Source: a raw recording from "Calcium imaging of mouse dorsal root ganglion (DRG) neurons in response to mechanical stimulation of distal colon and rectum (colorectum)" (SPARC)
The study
The authors remove mouse colorectum with its spinal nerves and dorsal root ganglia (DRG) still attached, keep them in warm Krebs solution, and image ganglia while stimulating the colorectum mechanically (distension, mucosal shear), then chemically. The collection was made to characterise colorectal sensory neurons' chemosensitivity and their location across DRGs.

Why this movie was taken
One of many recordings; it shows the L6 DRG of a male mouse (25.8 weeks, zymosan group). VGLUT2 sensory neurons express GCaMP6f, brighter when calcium rises; only a small share of a ganglion's neurons serve the colon. The file name suggests graded distension (15 to 60 mmHg), but this is not certain and onset times are not recorded. Top: widefield fluorescence, reduced in size. Bottom: the same field aligned, showing each spot's rise over baseline relative to its surroundings (black none, white 10%), lightly smoothed; it hides field-wide changes, and movement, focus shifts or debris can light it up. Rings or crescents during shifts are probably dust. 175 frames, one in 12 kept, over about 35 s (timing estimated from this mouse's other recordings); brief events can be missed. Scale unknown.

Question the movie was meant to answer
Do any neurons in this ganglion change their calcium signal during the recording, and if so which, when and how?

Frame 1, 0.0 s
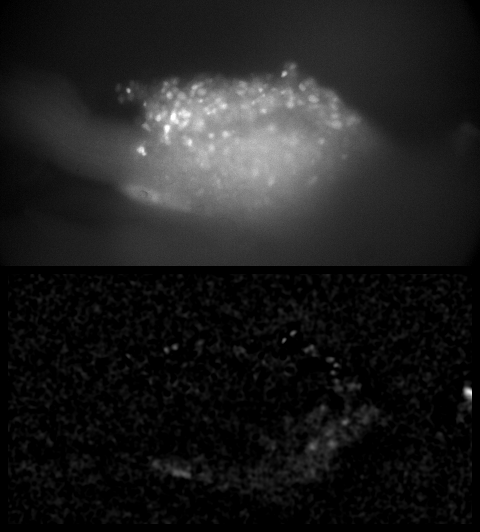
This L6 dorsal root ganglion holds the cell bodies of sensory neurons, packed most visibly along one margin, with a nerve or root trunk leaving at one end. Each neuron is pseudounipolar: a single stem axon splits, one branch running to a peripheral target and the other to the spinal cord. In mice, L6 supplies colorectal afferents through the pelvic nerve. Stretching the gut wall opens mechanically gated channels in their endings. The resulting spikes travel past the ganglion and can invade the soma, where voltage-gated calcium channels open and GCaMP6f brightens within a fraction of a second. The recording asks which few somata do this, probably during graded distension; zymosan, used to inflame the colon, may have sensitised them.

For now the ganglion looks at rest. Many somata already glow, but steady brightness mixes reporter level, resting calcium, depth and perhaps injury, so it does not identify active cells. In the deeper, blurred part, scattered light hides most single neurons. The change map shows only weak paired spots along the crowded margin and a faint haze across the opposite flank, more like slight displacement or a focus difference than firing. The strongest spot lies outside the ganglion, so it is probably not a neuronal response.

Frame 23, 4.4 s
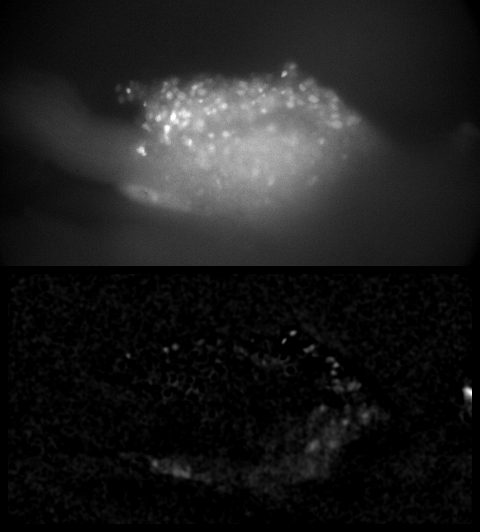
One neuron in the crowded margin fires briefly, while the rest of the ganglion stays quiet. Its compact spot rises within about 0.4 s to a peak at 1.8 s, halves in about 0.6 s and is nearly gone by 3 s. That is what a short burst of spikes should do: load one soma with calcium, which pumps and buffers then clear. Nothing else changes with it, so spontaneous firing is likely, although a stimulus cannot be excluded because no onset was recorded.

No soma shows a lasting rise. The spots along the crowded margin and the haze on the opposite flank persist at nearly constant strength. Thin rims now outline several bright somata, as expected if the tissue sits slightly displaced or defocused from baseline, since calcium would brighten whole cell bodies.

One deeper spot on the hazy flank, toward the ganglion's tapered end, is a little brighter at the end of the interval. It could be a blurred neuron starting to fire, but with so faint a rise it remains only a candidate.

This fits a period before effective stimulation, or afferents below threshold; the recording cannot yet separate these, and isolated spikes could be missed.

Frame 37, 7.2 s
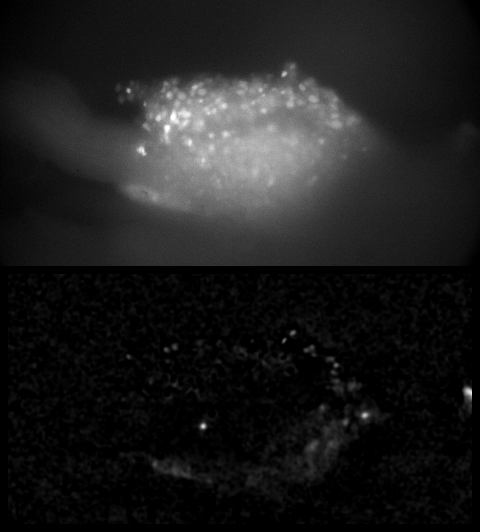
Two neurons have now switched on for seconds, the first sustained calcium responses here. One, near the ganglion's tapered end and probably the earlier candidate, rises from about 4.4 s, is strong by 5.2 s, then eases by about a quarter but stays up. The second, deep in the ganglion body toward the nerve trunk, appears at 5.6 to 5.8 s and is still climbing at 7.2 s. Both light as compact, soma-sized spots while the margin pairs and flank haze barely change, so displacement is a poor explanation.

Because a brief burst here loses half its signal in well under a second, responses lasting this long suggest repeated spiking that keeps calcium entering. The first neuron's decline could reflect adapting discharge; the second's climb, quickening spikes or accumulating calcium. Staggered onset would fit afferents with different thresholds under rising distension, but the tissue has not moved at all, so spontaneous firing is at least as likely.

The margin neuron that burst near 1.8 s does so again, peaking at 6.0 s and largely fading by 7 s. Two similar bursts about 4 s apart look like intermittent spontaneous discharge.

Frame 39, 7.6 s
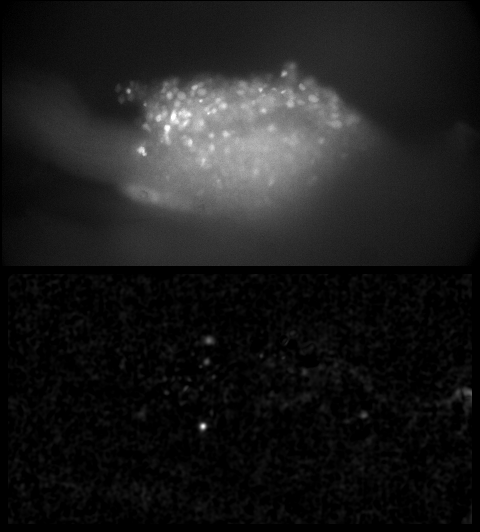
The neuron deep in the ganglion body keeps its high calcium through an abrupt movement of the tissue, which makes it the most secure response so far. By 7.6 s the ganglion has shifted and its focal plane has changed: small points in the crowded margin look sharper, while the long-standing margin pairs and flank haze, already weaker at 7.4 s, are nearly gone. That supports reading them as displacement rather than firing. The deep soma stays compact and at least as bright, probably because continued spiking matches calcium clearance.

The tapered-end neuron drops to a faint spot. Its decline was already under way, so its discharge may be slowing, but the focus change could account for much of the latest loss.

Two soma-sized spots appear in the crowded margin with the shift. They could be newly recruited neurons or cells brought into focus; only persistence or decay in steady tissue could tell. A distension step tugging the attached nerve might cause such a movement, but that is a guess.

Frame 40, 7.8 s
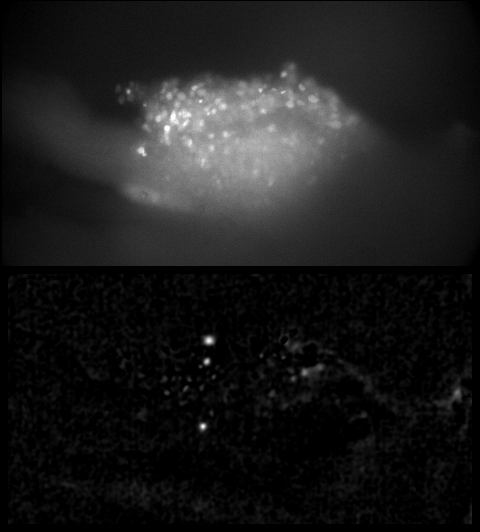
Two neighbouring neurons in the crowded margin are now probably firing. The soma-sized spots that appeared with the shift have both brightened sharply within 0.2 s, staying compact and round with no dark partner beside them. GCaMP6f can rise that fast when a burst of spikes opens somatic calcium channels. Their nearly simultaneous rise suggests a shared trigger, perhaps a stronger stretch of the colorectum recruiting afferents of similar threshold. Electrical coupling between neighbouring neurons, reported to increase in inflamed colonic ganglia [PMC4602093], is a more speculative alternative. Movement has not fully settled, so persistence is still the test.

The deep neuron holds its calcium with little change, consistent with continuing discharge. The tapered-end neuron has lost its compact signal, leaving only a faint edge beside a dark patch; it may have stopped firing, but the optical change there prevents a firm reading.

On that same side, several compact spots below the margin brighten over the same 0.2 s, much like the margin pair, so somata there may also be firing. The curved band and diffuse haze around them border dark areas and fit displacement or defocus better. Whether the compact spots decay while the band stays is what would tell them apart.

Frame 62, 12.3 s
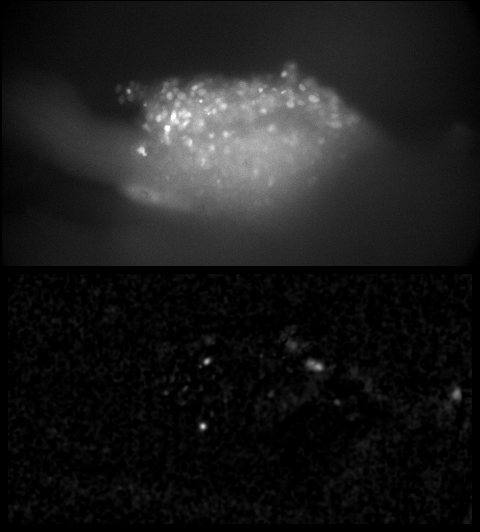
The ganglion's active neurons show very different discharge patterns through the held shift. The two margin neurons pass the test set earlier: both are strong from about 8 to 9.3 s, then the outer one fades and is almost gone by 12.3 s while its neighbour fades later and keeps a clear signal. Decline over two to three seconds is slower than clearance after one brief burst, suggesting dwindling spikes, perhaps from an adapting ending. The separate time courses argue against tightly shared coupling.

Two compact somata below the margin, toward the tapered end, respond only at the onset: both peak at 8.0 to 8.2 s and lose half their signal within about a second, while the curved band stays. This fits rapidly adapting afferents firing as the stimulus arrives, if it is stretch.

A brighter neighbour nearer the tapered end rises with them but stays up to 12.3 s. A second spot joins beside it around 10 s, so this broad patch probably holds two overlapping neurons.

The deep neuron dips by about a quarter near 8.6 s, peaks at 10.3 s, then declines, as bursts of varying strength would produce. A faint deeper spot from 11 to 12.3 s is only a candidate.

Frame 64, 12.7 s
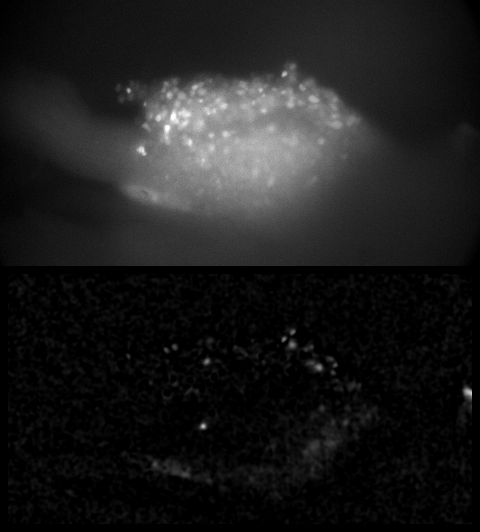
The ganglion is moving again, apparently back toward its position before the 7.6 s shift. Small sharp points in the crowded margin blur together, while paired spots, thin soma rims and haze along the opposite flank return within 0.4 s. The quiet opening showed a similar pattern, so this is better read as displacement and refocusing than as a wave of recruited neurons. Relaxing tension on the attached nerve, perhaps as distension eases or the gut wall moves, could cause it, but that is a guess.

The deep neuron still carries a compact calcium signal, slightly weaker by 12.7 s. Having lasted through both movements, it remains the most secure responder. The surviving margin neuron dims further, continuing its earlier decay, although defocus may contribute.

Nearer the tapered end, the broad patch narrows but loses only about a sixth of its strength as the tissue moves, while nearby focus spots vanish outright. It therefore probably contains a real calcium rise. The faint deeper candidate merges into the haze and remains unproven.

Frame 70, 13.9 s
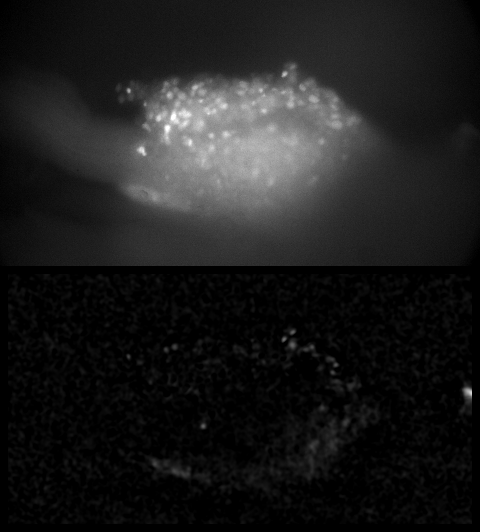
The active neurons are clearing their calcium, and for some the fall quickened around the time the ganglion moved back. The broad patch nearer the tapered end, steady until then, shrinks smoothly and is nearly gone by 13.5 to 13.9 s. The remaining margin neuron, already fading, drops faster and reaches a trace by about 13.3 s. The deep neuron, in decline since about 10.5 s, continues down to a weaker spot. The margin pairs and flank haze stay almost constant meanwhile, so the tissue has settled and defocus cannot easily explain these losses.

The smooth decay of the broad patch beside unchanged displacement spots supports real firing there.

Once spikes stop, calcium channels close, and pumps and buffers restore resting calcium over about a second, matching the fall of the patch. Its timing, and the margin neuron's quicker loss, suggest a shared drive that ended, probably easing distension, although no pressure record confirms it. The deep neuron's earlier and slower decline ties it less clearly to that drive. No new neuron is recruited.

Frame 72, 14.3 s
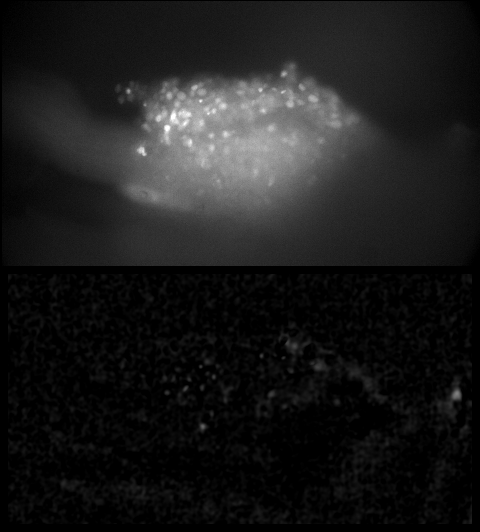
The ganglion is shifting and refocusing again, with no new neuron clearly firing. By 14.1 s the margin pairs and flank haze have faded together. By 14.3 s small points in the crowded margin look sharper, and a curved band borders a dark area toward the tapered end. This resembles the 7.6 to 7.8 s shift, so the many tiny spots now scattered through the margin are better read as cells coming into focus than as mass recruitment.

The deep neuron keeps a faint, compact signal at roughly the level it had at 13.9 s. Its calcium may be levelling off above rest, through slow clearance or sparse remaining spikes, though the focus change blurs small differences.

If this movement marks renewed stretch, which is a guess, the earlier responders should brighten again. Neither the margin pair of neurons nor the tapered-end neurons convincingly do so yet. One diffuse spot below the margin pairs outlasts them at 14.1 s, but is only a candidate.

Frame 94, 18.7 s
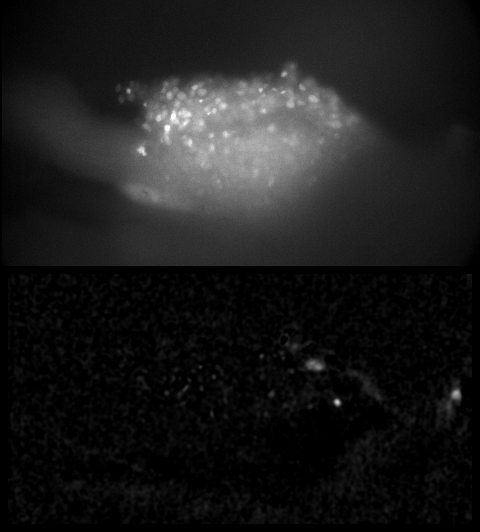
Two sites toward the tapered end have raised their calcium, probably through renewed firing. Both are faint at 14.3 s and clear by 15.1 s. The smaller, deeper soma stays compact and bright through about 17.3 s, then weakens modestly. It lies several soma widths from the neuron that responded at 4.4 s, so it is a different cell. The broad patch marks the earlier responders there and persists to 18.7 s.

The tissue is largely settled, and the deeper soma had no such strength after the similar 7.6 s shift, so displacement alone is a weaker explanation. Signals lasting over three seconds imply repeated spikes sustaining calcium entry, consistent with slowly adapting afferents under a held stretch, if there is one.

The inner margin neuron answers the shift with only a short burst, peaking near 14.9 s and gone by about 17 s, far weaker than before; its outer partner stays quiet. The intermittent margin neuron bursts at 15.9 and 17.5 s, during the hold and without any movement, again like spontaneous discharge. The deep neuron toward the trunk also flickers, with two small rises near 15 and 17 s, before fading by 18.7 s. The selective mixture is no replay of the first episode; adaptation or a different stimulus strength could explain it.

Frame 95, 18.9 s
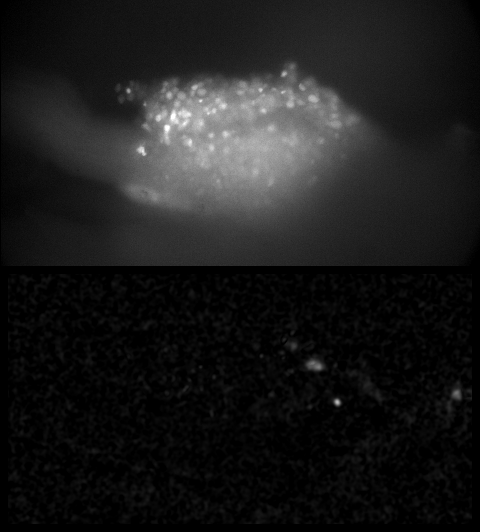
Both active somata toward the tapered end keep their raised calcium while the ganglion starts moving again, which strengthens the case that they are firing. Within 0.2 s the curved band, the neighbouring dark area and the sharp points in the crowded margin all weaken together, so the tissue is probably returning toward its baseline position and focus. If displacement had produced the two soma signals, they should have weakened just as much. Instead, the deeper one stays compact and nearly unchanged, and the broader one dims only slightly, so defocus accounts for little of either.

This moment resembles the start of the backward movement near 12.5 s, after which the active neurons cleared their calcium together. If the movement again marks easing stretch, which is still a guess, spiking should slow and both signals should fall over the next second or so. An interval of 0.2 s is too short to show that decay. No new neuron is recruited, and the deep neuron near the trunk and the margin pair of neurons stay quiet.

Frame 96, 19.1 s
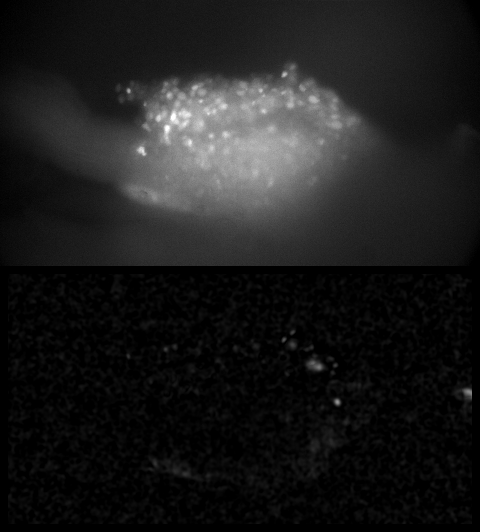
Both somata toward the tapered end still hold raised calcium as the ganglion completes most of its return, but both are now slightly weaker. The deeper one stays compact and in place; the broader one keeps its shape while dimming. Around them the margin pairs, a faint soma rim and the opposite-flank haze reappear, the pattern seen at rest and after the 12.7 s movement, so these mark displacement and refocusing rather than new firing.

Having kept their signals from the shifted position nearly back to the resting one, both somata probably contain real calcium rises. Their slight dimming could be the start of clearance as spiking slows, but a 0.2 s change during movement is too small to separate from defocus. A smooth fall over the next second in settled tissue, as after 12.7 s, would support firing that stops when the ganglion moves back. The neuron near the trunk and the margin pair of neurons remain quiet.

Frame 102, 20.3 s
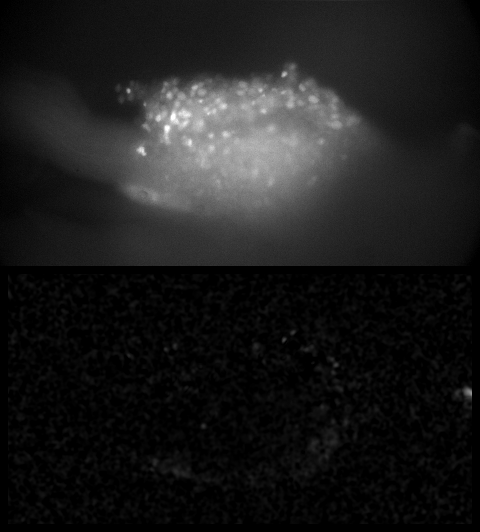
Both somata toward the tapered end have now cleared their calcium, as the last note predicted if spiking stopped when the ganglion moved back. The deeper, compact one falls fastest and is almost gone by 19.7 s; the broader one shrinks to a faint remnant by 19.9 s and is lost by 20.3 s. The margin pairs and flank haze hold nearly constant from 19.3 to 20.1 s, so defocus is a poor explanation for most of this decay.

This is the second time that responses have ended within about a second of backward movement. The repetition strengthens the link to a shared, phasic drive, probably distension being released, though no pressure trace confirms it.

By 20.3 s the margin pairs and haze weaken together, as at 14.1 s, so another shift is probably starting. A faint compact spot deep in the ganglion body, visible from 19.7 s, might be the earlier deep neuron re-engaging, but is only a candidate.

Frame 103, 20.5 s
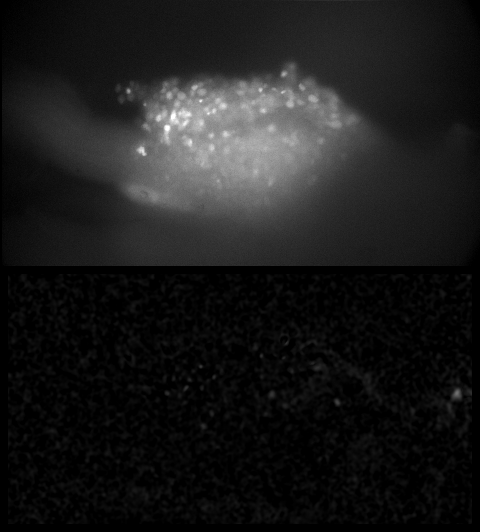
The ganglion has made its third abrupt shift, following those near 7.6 and 14.2 s. With outward movements 6 to 7 s apart and each earlier one held for nearly 5 s, the rhythm suggests a repeated drive. Stepped distension fits, but rhythmic contraction of the gut wall could pull on the nerve too. Over 0.2 s the margin pairs and flank haze vanish, small points in the crowded margin sharpen, and the curved band and dark area return toward the tapered end. These mark displacement and refocusing rather than mass recruitment.

One compact, soma-sized spot appears toward the tapered end, close to where the deeper neuron responded in the last episode. Renewed stretch may be making that neuron fire again, since GCaMP6f can rise this fast, but the refocusing could also reveal it. A weaker spot just below the margin is equally unproven. Growth or persistence in settled tissue would favour firing.

The faint spot deep in the ganglion body does not strengthen, so the earlier deep neuron has not clearly re-engaged.

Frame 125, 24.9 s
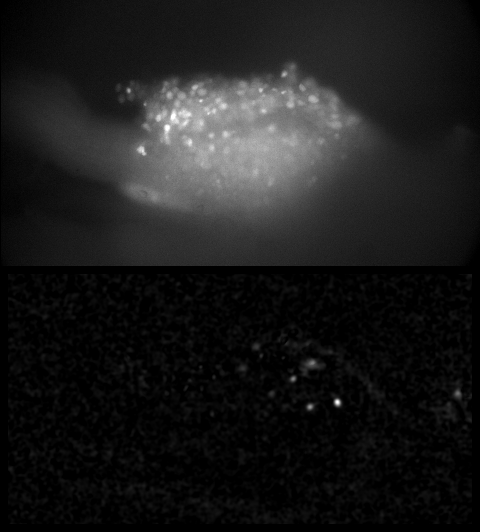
Several neurons toward the tapered end are firing together. The deeper soma that was only a faint spot at 20.5 s is intense by 21.3 s and stays compact and bright to 24.9 s, passing the persistence test with a second strong response. Nearly four seconds of raised calcium implies continuing spikes, as expected from a slowly adapting afferent if stretch is being held. A neighbour starts weakly, strengthens through about 22.7 s, then holds.

Nearer the margin, a soma that gave only an onset transient in the first episode now rises by 20.9 s and stays up. The soma beside it, another onset responder then, gives a weaker response until about 22.7 s and flickers afterwards. In the broad patch one half holds while the other dims, which fits two overlapping neurons with different adaptation. The curved band does not match these changes, so refocusing alone fits poorly, although it may add a fixed offset.

Wider and longer recruitment would suit a stronger stimulus or sensitisation by repetition, but neither is measured. The intermittent margin neuron bursts again at 22.3 s. The weak spot just below the margin never grows, so it was probably a focus effect. The deep neuron near the trunk shows at most a brief small flicker.

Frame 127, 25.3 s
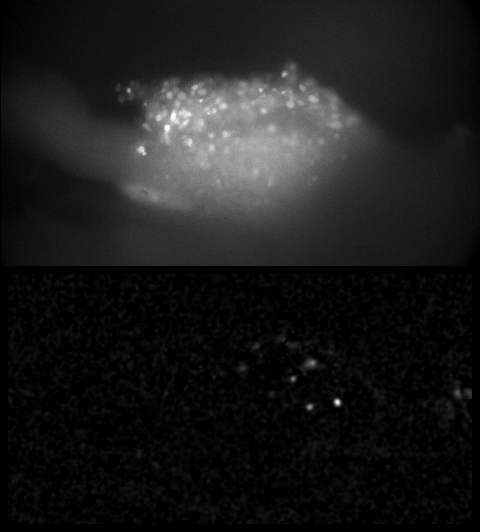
All four responding somata toward the tapered end still hold raised calcium as the ganglion apparently begins its third move back. Little changes up to 25.1 s. By 25.3 s the curved band and the small sharp points in the crowded margin have weakened together, as they did at 18.9 s. The deeper soma stays intense and compact, and its neighbour holds nearly steady. This supports real calcium rises in both, including the neighbour, which was less certain before. The soma nearer the margin dims slightly. The broader responder loses some of its spread while its centre persists, so part of that patch was probably displacement.

The shifted position has again lasted nearly 5 s, which strengthens the case for a regular, imposed drive such as stepped distension, though that remains unconfirmed. If stretch is now easing, all four should clear their calcium over the next second or so; the interval is too short to show it. No new neuron is recruited.

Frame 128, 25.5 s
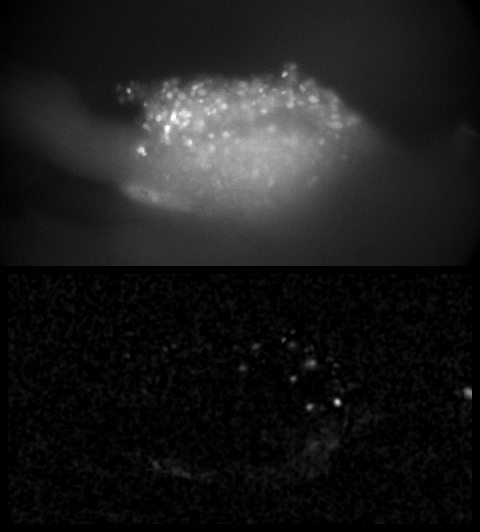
All four responding somata toward the tapered end still hold raised calcium as the ganglion nears its resting position, so their responses have now outlasted most of the third return movement. The margin pairs, the opposite-flank haze and a faint line along the far edge reappear within 0.2 s, the familiar pattern of displacement and refocusing. Meanwhile the deeper soma stays intense and compact. Its neighbour, the soma nearer the margin and the broader responder keep their places and dim only slightly. For the soma nearer the margin, the least tested of the four, this makes a real calcium rise more likely.

The slight dimming could be early clearance or residual defocus; only a smooth fall in settled tissue would show that spiking has stopped.

Two fainter soma-sized spots farther along the crowded margin, toward the trunk, also survive the movement. They may be weak responders, but remain candidates. No new neuron clearly fires.

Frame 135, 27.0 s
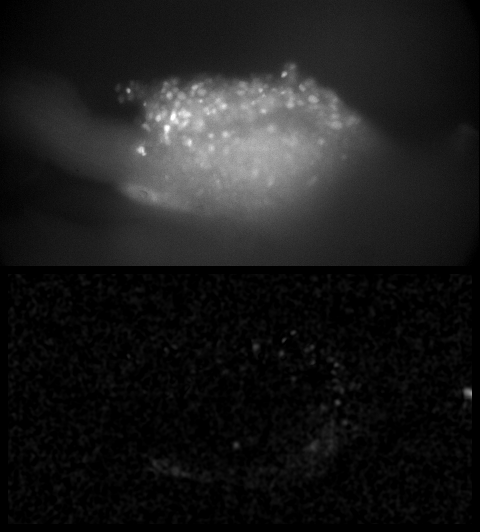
The four responders toward the tapered end are clearing their calcium, as expected if their spiking stopped or slowed sharply when the ganglion moved back. The neighbour of the deeper soma and the broader responder lose most of their signal by 25.9 to 26.1 s. The soma nearer the margin follows, and the strongly loaded deeper soma fades more slowly to a faint remnant by 26.6 s. The margin pairs persist, so defocus explains little of this. A third decline after return strengthens the link to a shared phasic drive.

One margin neuron does the opposite: a compact spot emerges at 25.7 s, peaks around 25.9 to 26.1 s, then dims by 27.0 s. This is the intermittent burster, at the soma that fired at 1.8, 6.0, 15.9, 17.5 and 22.3 s. Its earlier bursts came at rest and during holds alike, so this one probably fell after the return by chance rather than as a response to easing stretch.

Of the two weak candidates farther along, one decays with the responders, favouring real activity; the other persists and remains doubtful. A compact spot deep in the ganglion body appears from 26.6 s and strengthens. It lies several soma widths from the earlier deep neuron, so it is a second deep cell starting to rise while the tissue is still at rest.

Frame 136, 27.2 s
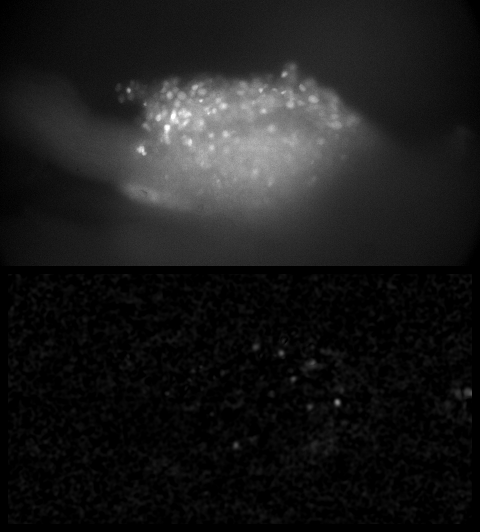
The ganglion is making its fourth outward shift, about 6.7 s after the third, and neurons toward the tapered end may be starting to respond again. Within 0.2 s the margin pairs and opposite-flank haze fade, the usual sign of displacement and refocusing. The near-constant interval favours an imposed, repeated stimulus such as stepped distension; the same preparation has been distended in 5 s steps with nifedipine in the bath [PMC6513768], which would make rhythmic gut contractions a weaker alternative if it was used here.

The deeper, most repeatable responder rises from a faint remnant to a compact, brighter spot. The broad patch and the soma nearer the margin return too, with a weak spot between them. Renewed spiking could do this quickly, but refocusing could too, so persistence is again the test.

The second deep neuron, first seen from 26.6 s, was already rising before the shift and keeps a similar strength through it. This favours a real calcium rise that the movement did not cause. The intermittent margin neuron brightens again before its previous burst has cleared.

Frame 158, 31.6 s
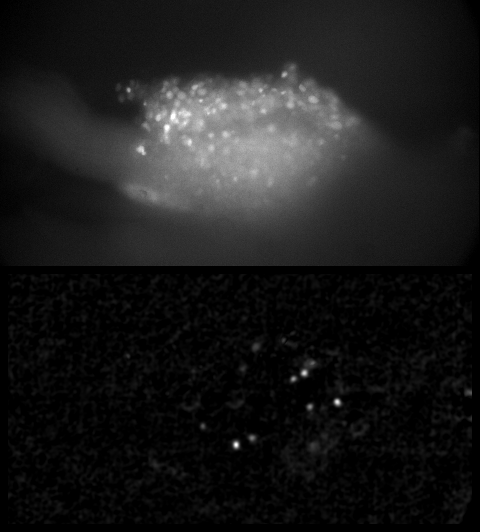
Several neurons are now firing through the held shift, with quite different time courses. The deeper soma toward the tapered end strengthens by 28.0 s and stays bright, while its neighbour and the soma nearer the margin hold weaker, steady signals, consistent with slowly adapting discharge. The soma just below the margin goes from almost nothing to intense by 28.0 s. It stays strong through 30.8 s, then dims clearly by 31.6 s while its adjacent spot barely changes, so reduced discharge explains this better than defocus. It is the cell that gave a brief onset transient near 8 s and a weaker response at 21 to 22.7 s; its discharge has lengthened from episode to episode since, as a higher-threshold afferent under rising stretch might do.

The second deep neuron is now convincingly active: its calcium peaks at about 28.2 s, sags at 29.4 s, then climbs to its brightest at 31.6 s, as repeated bursts would produce. A nearby soma follows a similar weaker course. The original deep neuron, toward the trunk, reappears from about 31.2 s, while the shift is still held. The intermittent margin neuron bursts once more, peaking at 27.6 s.

